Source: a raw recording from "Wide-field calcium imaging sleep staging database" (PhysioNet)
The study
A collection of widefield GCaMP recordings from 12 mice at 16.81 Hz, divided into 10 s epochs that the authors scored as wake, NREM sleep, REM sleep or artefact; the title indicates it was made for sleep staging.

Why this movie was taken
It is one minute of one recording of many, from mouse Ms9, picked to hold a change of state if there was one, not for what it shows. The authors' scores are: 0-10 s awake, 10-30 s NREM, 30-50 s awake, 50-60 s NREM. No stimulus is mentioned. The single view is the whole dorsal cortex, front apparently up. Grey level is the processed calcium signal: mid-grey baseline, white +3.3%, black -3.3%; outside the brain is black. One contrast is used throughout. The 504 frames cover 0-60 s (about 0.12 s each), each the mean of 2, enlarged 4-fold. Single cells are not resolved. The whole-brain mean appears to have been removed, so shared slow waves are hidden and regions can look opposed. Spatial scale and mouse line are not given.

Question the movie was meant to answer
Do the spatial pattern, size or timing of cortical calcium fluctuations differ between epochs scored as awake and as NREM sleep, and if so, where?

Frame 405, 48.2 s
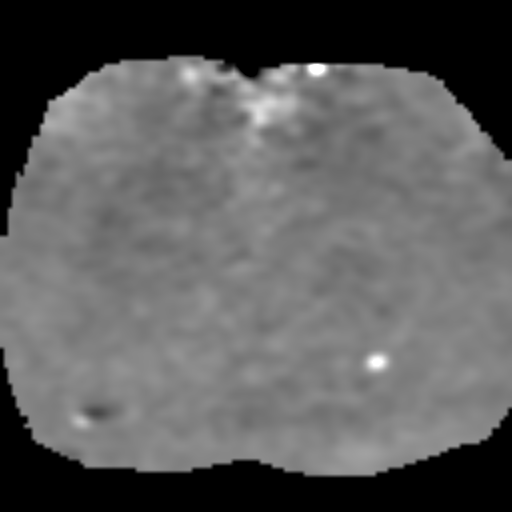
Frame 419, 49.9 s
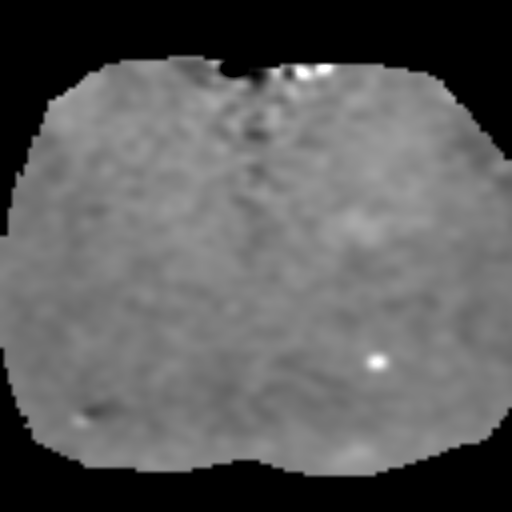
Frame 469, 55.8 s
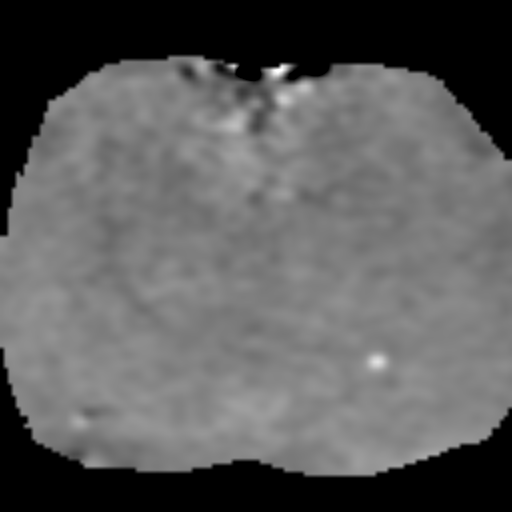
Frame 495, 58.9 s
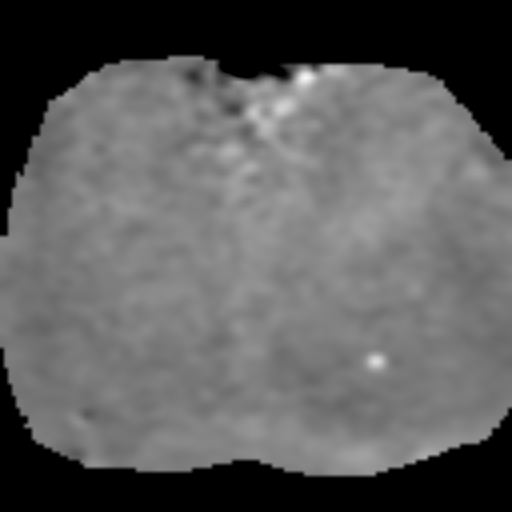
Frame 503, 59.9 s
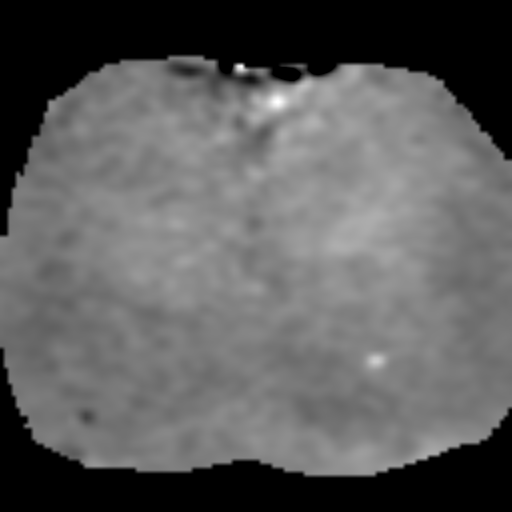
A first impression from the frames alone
The midline reverses from low to high within about two seconds after a central somatosensory rise. At 54.6 s central somatosensory cortex is up and the sinus and posterior midline are low. At 56.4 s the medial frontal patch is high in a branching form, an oval high area lies just behind it, and a high strip runs back to the posterior midline. If vessels stay constant while the mean is subtracted, this would be a cortex-wide calcium rise followed by a fall, the hidden slow event the movie was expected to lose. The oval is wider than the sinus strip, so medial motor or cingulate activity, venous volume, fluid movement along the midline or brain motion are alternatives. It is the clearest reversal in the contact sheets.

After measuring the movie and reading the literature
Midline of a mouse's cortex flips dark-to-bright
In one minute of calcium imaging from one mouse, the midline veins and the back midline cortex went once from darker to brighter than their surroundings in about 1.4 seconds while the touch areas did the reverse; the swing is in the pixels, but its cause cannot be told because the average signal was removed and blood was not recorded here.

What cannot be answered comes first: the removed mean, the haemoglobin channels and displacement are not in this record, so the cause of the reversal is untested.

The reversal itself is in the pixels, once, in one movie. In an epoch scored NREM, posterior midline, sagittal sinus and medial frontal patch were low at 54.3-55.1 s and high at 55.9-56.8 s, while somatosensory cortex on both sides went the other way. Of five traces tested, two (posterior midline and the area behind the frontal patch) exceed phase-randomised surrogates; sinus, frontal patch and right somatosensory do not. The change is symmetric across the midline and the brain edges were quiet, so sideways motion is unlikely; out-of-plane motion is not excluded. The two regions swing in near antiphase; somatosensory cortex does not lead over the minute.

Two patterns overlap. One is venous: with a template from the same mouse's other movies, side veins follow the sinus (r 0.72) and reverse with it, although their change is only 22nd of 482 and an earlier test was weak. The other is posterior-medial, wider than the sinus (14 against 8 pixels), and by position probably retrosplenial. Its opposition to somatosensory cortex holds in four of four movies of this mouse, survives removal of the sinus trace, and is stronger than all but 2-4 % of random region pairs in the same data. It is weaker in Ms7 and absent in Ms10.

Could processing have produced it? Forcing every frame to zero mean builds in some opposition and can print an inverted cortical signal onto veins. The random-pair control shows it does not by itself select this pairing, but it can set the sign and size of the vein part. Averaging two frames cannot create a 1.4-s change; selecting this minute and its clearest swing does favour a large event.

Similar steps appear in two other movies of the mouse, but sham maps do as well in 11 % of cases, edge jitter was raised around three of the four steps, and two straddle a scoring boundary. I claim neither repetition nor a sleep link.

A hidden cortex-wide rise and fall remains possible. Dust not following the sinus (weak), no NREM excess of fast vein signal and likely regression rather than subtraction (inferred) count against reading the veins as the inverted mean. Blood is at least as likely.

Regional opposition after global-signal removal, and sinus-related fluorescence, are described. Only this one reversal is new.

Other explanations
1. Hidden cortex-wide calcium rise then fall with constant vessels (first reader): about 30 % for the vein part. For: sinus and remote veins invert together at zero lag; shared 1-2 Hz sinus-vein signal above null in 3 of 4 Ms9 movies (not fc5). Against: the posterior patch is wider than a vein; dust does not follow the sinus (r 0.02 in fc6, -0.13 in fc7, -0.20 in fc2; weak, its gain is unknown); fast vein signal is not larger in NREM (0.038) than wake (0.051); the fast darkening in Ms9_fc2 at 34.7 s, which would favour calcium over blood, came with edge jitter (0.16 to 0.36), so it no longer counts. If the mean was regressed out, as in PMC5648115, vein residuals cannot simply be inverted to give it.
2. Residual blood volume or oxygenation: about 40 % for the vein part. For: vessel-shaped, mostly 0.1-0.5 Hz. Against: zero lag to somatosensory cortex and some 1-2 Hz signal. Not testable here.
3. Motion or midline fluid: about 20 %. For: noisy frontal patch, jitter around several repeats. Against: symmetric profile and quiet edges at the event itself.
4. Frontal midline cortical activity: about 10 % for the frontal patch and oval; the oval is about as wide as the vessel signal there.
5. Selecting the largest swing: rejected for posterior midline and oval only; not rejected for the other three traces tested, nor for the apparent repeats (11 % of sham maps).

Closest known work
Nearest opened: PMC5648115 (passages read). Same: mouse GCaMP6 at 16.8 Hz with the global signal regressed; under anaesthesia anterior (cingulate, motor, somatosensory) opposed to posterior (retrosplenial, parietal, visual) in the delta band. Differs: averaged connectivity, no sleep; the passages read show no single reversal or vein signal.
PMC9653484 (passages read). Same: cortex-wide calcium across sleep with global signal regressed; retrosplenial/visual opposed to motor, somatosensory more active in NREM. Differs: state averages.
PMC12119086 (passages read). Same: non-neuronal midline signal; the authors suspect a sagittal sinus contribution in midline cortex. Differs: GFP controls, mainly two-photon.
PMC7758068 (abstract only): large low-frequency blood-volume oscillations in NREM.
What is left as new: only the description of one 1.4-s reversal combining both patterns.

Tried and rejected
- Repeated or spliced frames: none.
- Sideways displacement: change is symmetric. Dust-shift fit and lower-left dipole drift over the minute and gave no verdict.
- Mean removal as sole cause of the posterior/somatosensory opposition: random bilateral region pairs in the same data are rarely as negative (2-4 % in Ms9).
- Repetition of the event as evidence: withdrawn, sham maps reach it in 11 %.
- 'Repeats are all in wake': withdrawn for fc7, whose steps straddle scoring boundaries.
- Fast darkening in fc2 as evidence against blood: withdrawn, edge jitter.
- NREM-specific fast vein signal: not found.
- Side-vein test with the in-movie vessel map was weak (0.26); the independent template was positive. Both are reported.

